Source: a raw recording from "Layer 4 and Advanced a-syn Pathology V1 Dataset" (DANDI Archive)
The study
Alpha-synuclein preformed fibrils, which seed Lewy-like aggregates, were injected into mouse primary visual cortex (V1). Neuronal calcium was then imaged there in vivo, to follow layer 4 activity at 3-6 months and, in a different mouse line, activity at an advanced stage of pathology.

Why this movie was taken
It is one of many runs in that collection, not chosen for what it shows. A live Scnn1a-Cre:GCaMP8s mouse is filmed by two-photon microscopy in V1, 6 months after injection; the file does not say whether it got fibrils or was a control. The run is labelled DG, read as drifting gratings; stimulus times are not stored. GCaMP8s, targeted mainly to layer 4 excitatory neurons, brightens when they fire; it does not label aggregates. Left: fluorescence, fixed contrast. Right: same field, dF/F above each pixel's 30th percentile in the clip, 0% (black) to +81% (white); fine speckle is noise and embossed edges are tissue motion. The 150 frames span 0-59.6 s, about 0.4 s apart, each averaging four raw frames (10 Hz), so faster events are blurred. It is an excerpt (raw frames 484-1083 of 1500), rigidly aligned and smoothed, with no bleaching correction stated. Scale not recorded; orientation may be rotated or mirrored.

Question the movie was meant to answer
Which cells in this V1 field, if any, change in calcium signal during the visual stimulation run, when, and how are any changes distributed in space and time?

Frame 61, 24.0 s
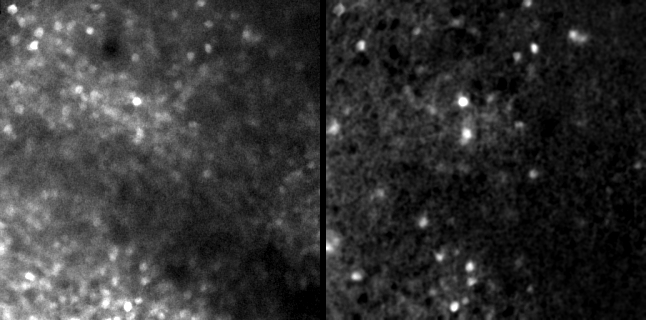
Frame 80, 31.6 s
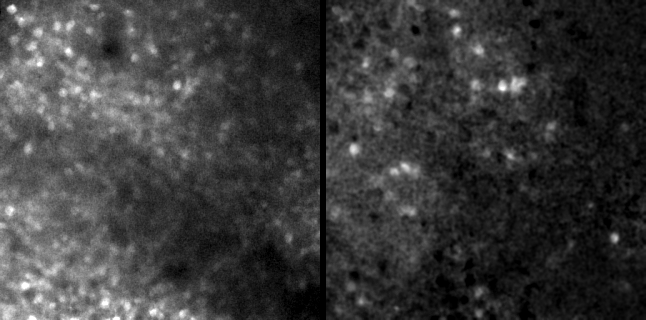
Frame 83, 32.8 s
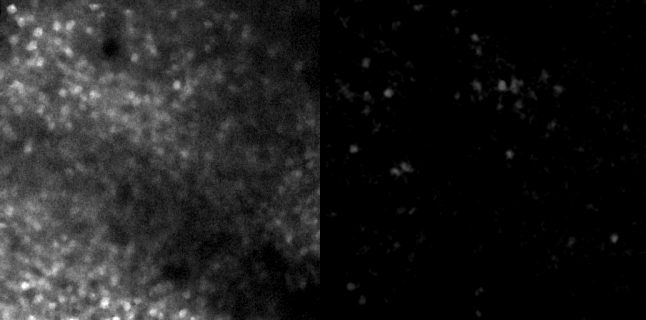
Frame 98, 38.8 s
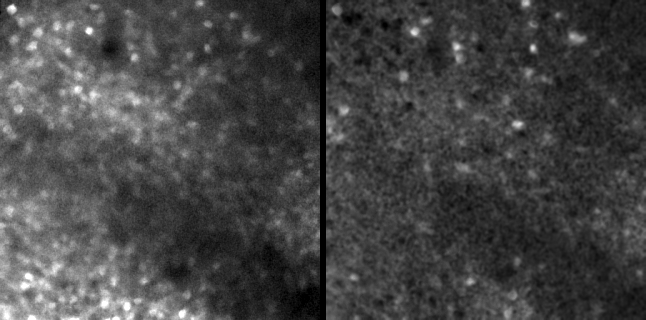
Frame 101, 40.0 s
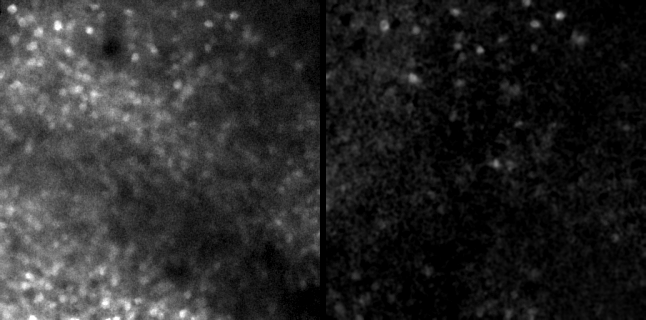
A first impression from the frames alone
The deepest dark pits fall on cells that fire strongly at other times. Seen: at 52.4 s the four clearest pits in the upper patch appear to coincide with somata that were bright elsewhere in the clip: the two vessel-flanking cells, a cell bright at 15-20 s and 38.8 s, and a cell bright near 18-24 s. The last cell is also dark at about 2.0, 8.4 and 56.0 s, then bright at 57.6 s. One vessel-flanking cell is also dark at 24.0-27.2 s. The notes call the pits silent somata but do not identify them. Inference: active neurons may be actively suppressed below their usual level when the local network is driven by a non-preferred stimulus, or after a bout. A duller explanation is likely to contribute: cells active for much of the clip have a raised 30th-percentile baseline, and bright somata take a smaller fractional lift from surrounding haze.

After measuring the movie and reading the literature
Dark spots on firing cells: mostly baseline artefact
Some brain cells look like dark holes when the tissue around them brightens, but most of this comes from the display, which sets a high reference level for cells that fire a lot and makes bright cells gain relatively little from surrounding glow.

The test that would settle suppression, pit times against stimulus direction, cannot be run: stimulus times are not stored. Axial motion cannot be measured in one plane either. What follows judges the pits from fluorescence alone.

The sighting is right. At 52.4 s, 4 of 4 named pits lie on somata that brighten elsewhere, though only two are among the four deepest. Across 230 somata, deeper pits go with more active cells (rho -0.49), and the same holds in 5 of 5 other movies from the same mouse and three others.

Suppression is not supported. At 52.4 s, 4 of 4 cells are above their own quiet level, by 6 to 22%, while the surround stands 11-14% above its reference. A cell busy for much of the clip has a raised 30th percentile, so its resting level reads negative; a cell with much light of its own gains proportionally less from haze. With a 5th-percentile baseline the association in this movie disappears (rho +0.09), and quiet cells then have more pit-frames than active ones (2.21% vs 1.33%). This is the refutation the first reader proposed.

After haze subtraction, active cells are not lower when haze is high: 0 of 76 fall below -0.05 F0, and in 6 of 6 movies their quiet level is above that of quiet cells. Injected sustained suppression of 5% is detected. No undershoot follows 111 bouts.

Evidence the other way: two of the four cells rise less than haze predicts and keep pits near -0.15 with the low baseline, though residuals this low are commoner at background spots. The low-baseline association stays significant in 3 of 5 other movies and, with brightness controlled, in 1 of 5. Two of them keep an excess of pit-frames in active cells, and in the three other mice 23-50% of pit cell-frames fall below the soma's own 5th percentile. Deficits of about 5% in a few frames would be missed.

Processing could produce the pattern: the 30th percentile is taken within a 600-of-1500-frame excerpt, pixel by pixel, and the black level is clipped at zero. Four-frame averaging and smoothing could hide brief true dips; the true resting level over the full run is unknown.

Seen: pits, their cells, and their dependence on baseline. Inferred: that shared out-of-focus neuropil is the haze. Untested: stimulus tuning and fibril effects. The nearest paper opened, PMC7815594, already describes real negative deviations in tonically active neurons, so even a true positive would not be new in kind. The record has no analysis and no source paper was found.

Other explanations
Active suppression by a non-preferred stimulus, about 6%. For: residual shortfalls in individual cells, and pits on low soma frames in the three other mice. Against: no active-cell low level in high-haze frames in 6 of 6 movies, and the association mostly vanishes with a low baseline. The decisive test, against stimulus direction, cannot be run.
Axial motion as main cause, about 4%. For: pit number falls with image sharpness (rho -0.71). Against: it also rises with haze (+0.65), and haze lowers normalised sharpness, so the two are confounded; no relation to residual lateral shift, which is at most 0.45 px. Axial displacement cannot be measured in one plane.
Post-bout undershoot, about 1%. Against: 111 bouts in active cells of a 171- to 230-soma set, post minus pre minimum median +0.005 F0, p 0.50.
Silent somata: not the main class here; 5 of 5 pitted cells at frame 132 are above median activity. Bright quiet cells do pit too, and more than active ones with the 5th-percentile baseline.

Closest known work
Nearest: PMC7815594, Curse of Negativity (opened, passages read): inhibition of tonically active neurons gives negative deviations from baseline. Same: negative dF/F in active cells. Differs: genuine inhibition, which is not shown here.
PMC5823956, FISSA (opened): neuropil contaminates somata, subtraction can create negative transients, 5th-percentile baseline. Differs: no pits in a percentile dF/F movie.
PMC5519560 (opened): in mouse V1 neuropil dF/F to gratings exceeds somatic dF/F; contamination scale about 0.6. Differs: layer 2/3, OGB/GCaMP6s.
PMC6971207 (opened): layer 4 Scnn1a V1, somatic and neuropil responses change oppositely with familiarity. Differs: plasticity over days.
PMC8643497 (not opened, search entry only): alpha-synuclein model with cortical imaging.
Left as new: nothing biological, only a caution about this display.

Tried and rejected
Withdrawn from my first version: that strongest-haze frames pit mainly quiet cells. Of the ten haziest frames, only 3 (110, 21, 22) have most pits on cells at or below median activity; 7 favour active cells, and frame 141 has 2 of 3 above median.
A no-suppression surrogate keeps 73% of pits and all five at frame 132, so 27% are not reproduced; it is partly circular and not relied on.
Surround weight is uncertain: vessel slope 0.43, weights 0.7-1.2 scanned. At 1.2 the active gap is slightly negative (-0.007), quiet -0.035 and background -0.069, which indicates over-subtraction.
The lower-envelope slope of soma on surround is higher in active than quiet cells in 6 of 6 movies, opposite to suppression, but correlated firing may raise it.
Sparse injections: 20% F0 for a single frame is detected by the minimum-based gap, 10% for three frames is visible, 5% is not clearly separable.

